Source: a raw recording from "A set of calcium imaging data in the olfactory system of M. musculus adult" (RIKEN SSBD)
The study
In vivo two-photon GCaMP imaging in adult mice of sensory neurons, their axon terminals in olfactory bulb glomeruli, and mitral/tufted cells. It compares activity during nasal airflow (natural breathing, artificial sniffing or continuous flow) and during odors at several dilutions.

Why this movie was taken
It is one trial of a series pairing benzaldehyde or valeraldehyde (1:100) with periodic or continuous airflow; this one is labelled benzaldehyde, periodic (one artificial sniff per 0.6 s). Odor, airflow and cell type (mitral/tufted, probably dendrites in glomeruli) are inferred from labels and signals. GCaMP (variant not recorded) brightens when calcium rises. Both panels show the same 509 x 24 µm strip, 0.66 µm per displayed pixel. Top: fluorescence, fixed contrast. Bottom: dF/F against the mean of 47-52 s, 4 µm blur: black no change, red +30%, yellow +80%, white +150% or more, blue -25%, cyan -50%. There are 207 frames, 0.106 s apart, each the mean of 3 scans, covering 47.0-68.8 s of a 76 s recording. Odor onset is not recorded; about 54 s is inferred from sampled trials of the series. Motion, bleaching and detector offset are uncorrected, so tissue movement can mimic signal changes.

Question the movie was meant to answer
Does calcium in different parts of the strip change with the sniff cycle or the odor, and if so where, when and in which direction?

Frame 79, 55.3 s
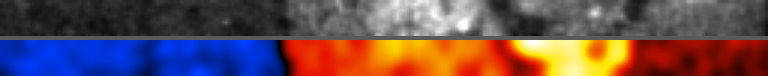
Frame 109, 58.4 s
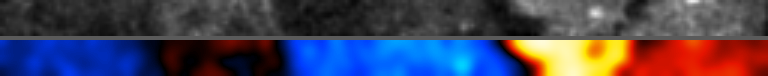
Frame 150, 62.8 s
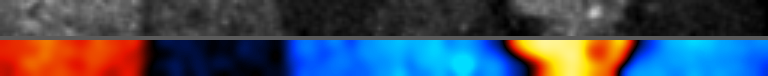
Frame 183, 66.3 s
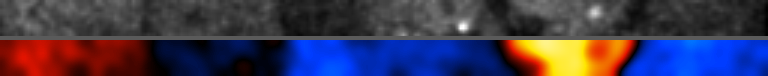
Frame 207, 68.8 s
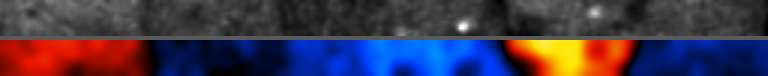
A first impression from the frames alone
After odor, two neighbouring glomeruli share an inverted sniff phase. Seen, from the notes' traces: the brightest glomerulus returns from 63.6 s about half a cycle from its pre-odor phase, and the small plateau ripple in the dim gap is about half a cycle from its own odor pulses. With a 0.6 s cycle, the two post-odor peaks fall at about the same phase. The farthest patch and the glomerulus beyond the gap keep their old phase, so clock drift is not the cause. Inference: during the after-effect these two may be excited between sniffs, or pulled down by each sniff. This could come from clean-air pulses diluting residual odorant, airflow-driven inhibition over tonic drive, or a receptor response that changes sign. The notes listed the two shifts separately, not as one shared phase.

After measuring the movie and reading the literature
After odor, one glomerulus pulses half-cycle off
After a strong benzaldehyde puff, one smell-processing unit in a mouse's olfactory bulb falls silent and then resumes full-size sniff-locked pulses half a sniff cycle away from its usual timing, while its neighbour, still bright from the odor, shows only a faint ripple at nearly the same timing.

What could not be tested comes first: odor and air traces, sensory axons, other sniff periods and other animals are missing, so no mechanism is established. Everything concerns one strip with two benzaldehyde trials.

Glomeruli in this strip brighten once per artificial sniff, each at its own phase. With benzaldehyde the brightest glomerulus (D) flashes, fades and goes quiet; the dark gap glomerulus (E) pulses with each sniff and then holds a plateau.

The core observation holds. Before odor none of 20 D cycles is far from D's mean phase; from 63.8 to 67.9 s all 12 are, with nearly normal amplitude, about half a cycle off. After valeraldehyde none of 18 is. E's ripple is away from its odor-period phase in 18 of 18 cycles, and within 85 ms of D. Glomerulus A is not displaced in any of 18 cycles, so the clock is sound, and three-scan averaging cannot shift D but not A.

E's ripple is 4-6% of its plateau. Within E it grows with odor-evoked brightness rather than consistently with static brightness, and the static bright spot does not share it; leakage from D before odor is at least 2.5 times too small. A diffuse background signal is harder to dismiss: F and C show tiny ripples near E's phase in part of the post-odor period.

Several measurements oppose a shared inversion. B has nearly this phase before odor (20 of 20 cycles) and after (17 of 18). D is off-phase already during odor (12 of 14 cycles, at 0.6-0.7 cycle), when E is in its usual phase. F is itself displaced, weakly, until about 66 s. D's waveform is not turned upside down: its harmonic relation stays 0.16-0.19, where simulation puts a dip at 0.67. The same simulation shows that strong inhibition leaving a short window looks like a moved pulse, so delayed excitation and rectified inhibition stay open. E's relation (0.74, 0.5-0.95) favours dips but is imprecise.

My reading is that D resumes ordinary bursts at a displaced phase, while E is probably a persistent response nicked by each air pulse; a common cause is unlikely. Odor-evoked phase shifts (PMC7378796) and inhalation-linked suppression (PMC6597857) are known. Left as new is a displaced phase after the odor, for the 4.8 s seen, with amplitude recovered first. The likely source paper, on phase coding, could not be read and may show it.

Next: follow recovery past 68.8 s, vary sniff period, and image sensory axons with odor and flow recorded.

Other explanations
Shared sign inversion of both (first reader): for, D and E within 85 ms, both only after benzaldehyde; against, D's waveform is kept, modulation is about 45-50% of mean in D and 4-6% in E, D is off-phase during odor while E is not, and B has that phase anyway. About 20%.
Dilution of residual odor by air pulses: about 35% for E, 10% for D (needs rectification).
Inhibition locked to airflow, for example with A (opposite phase; E-A correlation -0.7 to -0.85): about 35% for E. Correlation between signals on one clock proves nothing.
Diffuse background signal common to several areas: E's phase also appears as 4-9% ripples in F at 61.5-63.8 s (both trials) and in C at 63.6-68.8 s. Against: A does not carry it. About 20% for E, under 3% for D.
Light from D: leakage before odor is at most 2.5% of D, 0.4 against E's 1.0-1.8, and E ripples while D is almost silent; minor contribution possible late. Under 5%.
Tissue movement or brightness: in E, ripple scales with odor-evoked gain (0.062±0.006, 0.035±0.006), not consistently with static brightness (0.019±0.004, -0.010±0.004), and the static bright spot minus surround shows no ripple at E's phase. About 5% for E.

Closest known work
Nearest opened: PMC7378796 (passages): sniff-locked OSN and M/T activity, odor-evoked phase shift in putative mitral cells and inhalation-linked hyperpolarization in putative tufted cells. Same: odor moves sniff phase. Different: no post-odor period in the passages seen. Left as new: a half-cycle displaced phase with near-full amplitude after odor ends, for the 4.8 s observed.
PMC6597857 (passages): artificial inhalation; a minority of M/T cells show inhalation-linked suppression, also with clean air alone. Same kind as E's proposed dips; not on a post-odor plateau.
PMC8059884 (passages): glutamate signals returning slowly after odor offset; like E's plateau, no phase analysis in the passages seen.
PMC3610170 (passages): glomerular M/T imaging, offset effects tied to sniff bursts; no phase inversion seen.
PMC13116878, PMC3027679 (passages): airflow-driven basal activity and flow-dependent responses; no post-odor phase shift seen.
Iwata et al. 2017: not openable, probably closest of all. PMC3761593 (tried for an odor-afterimage paper recalled from memory): not in the collection.

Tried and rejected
Rejected: the phase as unique to D and E (B has it); my earlier statement that F keeps its phase within 0.05 cycle throughout (true only from 66 s); leakage from D as main cause of E; movement or brightness as main cause of E; clipping and repeated frames.
Cautions: A's harmonic relation changes from about 0.72 to 0.37-0.40 although its phase moves only 0.05, so this relation is not a pure sign test. E's own odor pulses have 0.40 (0.36-0.44), hence a mirror image of them would be 0.90, still inside E's interval. Early fits with a cubic trend were replaced by fits with drifting amplitude and second harmonic; the phases agree within a few hundredths for D and E.
Processing: 3-scan averaging attenuates harmonics but cannot move the first-harmonic phase by half a cycle in D and not A in the same frames. The third harmonic aliases to about 4.4 Hz, away from the second at 3.3 Hz (calculated). The excerpt ends at 68.8 s, so return of the old phase is unseen. The dF/F baseline was not used: phases come from the gray panel.

